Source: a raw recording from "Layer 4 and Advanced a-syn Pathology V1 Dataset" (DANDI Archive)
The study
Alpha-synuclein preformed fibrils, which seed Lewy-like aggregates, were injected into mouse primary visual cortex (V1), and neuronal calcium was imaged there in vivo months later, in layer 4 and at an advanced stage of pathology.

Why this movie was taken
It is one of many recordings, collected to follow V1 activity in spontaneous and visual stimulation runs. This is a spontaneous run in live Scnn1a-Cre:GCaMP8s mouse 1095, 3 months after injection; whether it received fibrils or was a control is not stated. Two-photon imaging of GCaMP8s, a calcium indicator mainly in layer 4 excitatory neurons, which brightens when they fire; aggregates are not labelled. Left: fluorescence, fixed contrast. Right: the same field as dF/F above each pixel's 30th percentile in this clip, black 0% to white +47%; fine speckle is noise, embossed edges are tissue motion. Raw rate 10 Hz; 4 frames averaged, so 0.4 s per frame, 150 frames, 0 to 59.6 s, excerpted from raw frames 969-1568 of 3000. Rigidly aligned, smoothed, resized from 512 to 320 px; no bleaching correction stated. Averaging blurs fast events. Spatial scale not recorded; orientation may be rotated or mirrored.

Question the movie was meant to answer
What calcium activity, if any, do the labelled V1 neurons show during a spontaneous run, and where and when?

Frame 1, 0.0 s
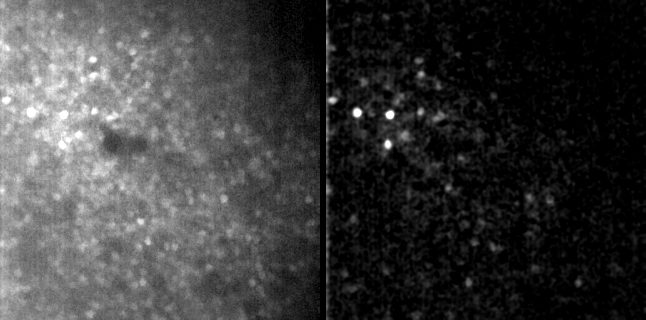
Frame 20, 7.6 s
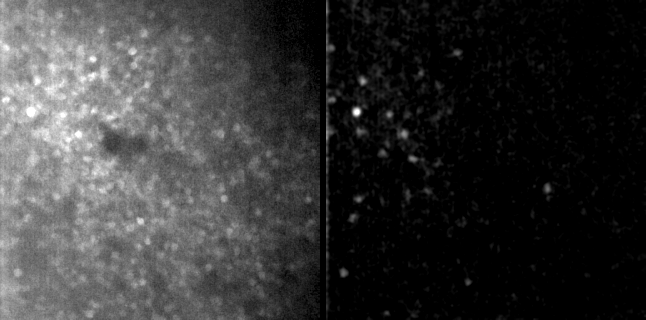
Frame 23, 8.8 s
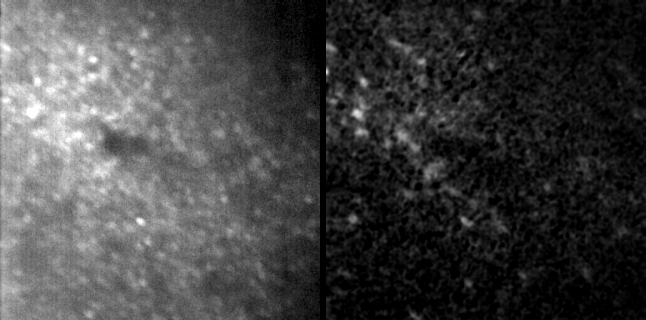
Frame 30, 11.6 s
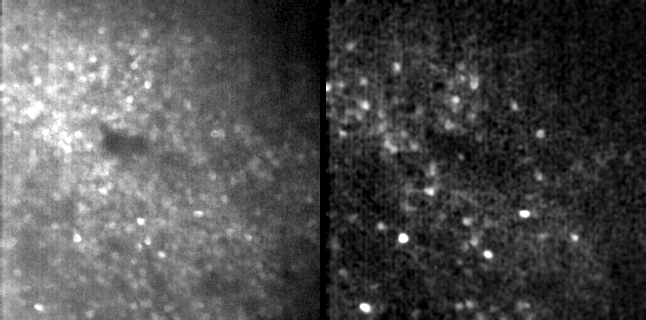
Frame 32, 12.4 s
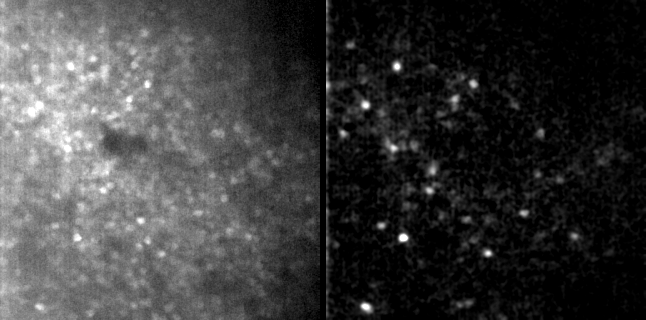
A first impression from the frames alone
Two slow brain-position states split the minute and may decide which neurons can be seen. Seen: a thin bright line at the edge of the dF/F panel is present at about 0-8.4 s and again from about 40.8 s to the end. It is absent in the sampled frames from 12.8 to 38.8 s, so the tissue probably sat in a different position in between. The two neurons beside the gap that recur (0.0 s, 40.8 s, 46.8 s) and a soma at the adjoining field edge are prominent mainly in the first and last periods. Inference: if the sideways offset came with a depth offset, part of their shared absence and later return, and so part of their 0.87 correlation, could be focus and not common firing. It cannot be the whole cause, because these cells also jump and fade within each period. The notes treat only fast shifts as a confound, not this slow one.

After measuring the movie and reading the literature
Slow sideways slip does not switch neurons on
The image slipped sideways by about one pixel during the minute, perhaps with a slight change in the slice of tissue imaged, but two neurons beside the dark gap were each both bright and silent at the same sideways position, so the slip alone does not decide whether they are seen; a smaller effect of focus remains untested.

The decisive test, matching frames to a z-stack, cannot be run; depth is judged only from texture.

The reader asked whether two layer 4 neurons beside a dark gap vanish together because the brain sat in a different place mid-minute.

The slip is real but small. The bright edge line marks frames that registration moved by one or two raw pixels. Position goes from about -0.6 px, through a motion bout in frames 23-40, to about +0.4 px, then back to about -0.8 px from frame 101. The states are less clean than described: the line is off again in frames 119-130 and 136-139.

The shared silence is also real in 3 of 3 cells: 0.17-0.20 dF/F early, about zero mid, 0.12-0.18 late; P1-P2 r = 0.90.

Sideways position does not link these for P1 and P2. With the line off at 119-130 both are near their brightest; with it on at 141-150 they fall to baseline. At the same x, both span silent to bright. At 7 clean transitions the expected sign occurs in 3 of 7 for P1 and 4 of 7 for P2. The one return, at frame 101, does coincide with a jump.

Depth is harder to exclude. Texture in quiet pixels over 100 px away differs between epochs, and texture covaried with position in five of six movies. A small plane change is inferred; hidden activity could contribute. For the pair, texture fails at the key moments: lower at 101-105, when both are bright, than at 141-150, when both are almost silent.

Several measurements go the other way. Six texture components predict held-out traces (R2 0.57 P1, 0.32 P2, 0.67 edge soma). In 26 frame pairs matched for position and texture, P1 differed in 13, P2 in 7, the edge soma in 5, and P1 with P2 in only 4 from one episode. Five of 25 recurring brighter cells kept their gain at 141-150; 11 returned. Adjustment lowers the pair's r to 0.66-0.77, or 0.43-0.61 late, although held-out residuals keep 0.65-0.83. The edge soma is undecided, and some inflation of the pair's correlation is likely.

So the observation is partly confirmed and the caution fair, but the title's claim that position states decide which neurons are seen fails for 2 of 2 tested neurons as regards sideways position, and is unproven for depth. Axial motion distorting V1 activity is known (PMC7318612). The record reports none of this and no source paper was found. Fibril status is unknown, so nothing bears on pathology.

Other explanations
1. Focus states produce most of the pair's shared absence and return (about 10%). For: points (a)-(e) above; 19 of 296 cells were dimmer and 25 brighter in both active periods, so changes have both signs. Against: bright and silent at the same x, and the 101-105 versus 141-150 mismatch in 2 of 2 cells. Of the 19 dimmer cells, 9 returned to mid level at 141-150 and 4 kept the change.
2. Residual misalignment or in-plane warping (about 3% as main cause). Against: block shifts between states are at most 0.19 raw px after alignment.
3. Fixed column stripes or interpolation make the texture axis (about 10% for the axis). For: the first far axis correlated with x late (-0.59). Against: it survives sensor-frame column subtraction and smoothing, with no x correlation within mid (r -0.12 far, 0.02 all), though r with y was 0.46.
4. Arousal moves the brain and recruits cells together (about 35%; compatible with the best explanation). For: the bout at 23-40 and the jump at 101. No behaviour record, so not testable.
5. The texture is unmasked activity or neuropil, not depth (about 30%). One green channel cannot separate them.

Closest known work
Nearest: PMC7318612 (opened by passages), mouse V1 two-photon imaging. Same: z-shifts of several microns during behaviour change apparent activity and altered apparent correlation with running; it adds that somata change relatively little for shifts of a few microns. Different: VIP-cell boutons and a vessel channel that measures z; here somata, no marker, slow 1-px states. Left as new: only this movie's description, no new principle.
PMC8643497 (opened by passages): PFF-seeded mice, S1; pairwise correlations unchanged when stationary, raised during whisking. Different region, seeding site and time.
PMC5030095 (opened by passages): L2/3 and L4 of V1; in darkness excitatory cells were largely non-responsive to locomotion; mice with excessive movement artefacts were excluded. Bears on rival 4.
PMC7187339 (motion artefact review; search opening only, a check, not opened).

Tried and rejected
Sharpness as a focus proxy: whole-field contrast is about 5% lower in mid (a check plot), but quiet-cell contrast barely differs (0.1035 early, 0.1057 mid, 0.1073 end), so no depth estimate. First texture axis followed P1 (r 0.85 late); after masking the pair and more active sites the far version did not (r 0.11), so the first was partly activity. That far axis followed x late, so stripes were removed and it was repeated. Step counts at 101 (16 cells up, 6 down by over 5%) resemble frame 89 (10 up, 6 down). P2's soma peak locks onto a neighbour when silent, so it gives no focus test. Z-stack matching: impossible.
Processing: the edge line is made by the integer registration and the edge fill. The dF/F baseline (30th percentile) falls in the mid period and sets it near zero by construction, but the brightness contrast is also in raw intensity (P1 soma 3248 mid, 4041 at 119-130; P2 2994 and 3946). Four-frame averaging blurs order at frame 101 below 0.4 s, so jump and rise cannot be ordered. The excerpt is 600 of 3000 raw frames with one return, so recurrence is not tested.

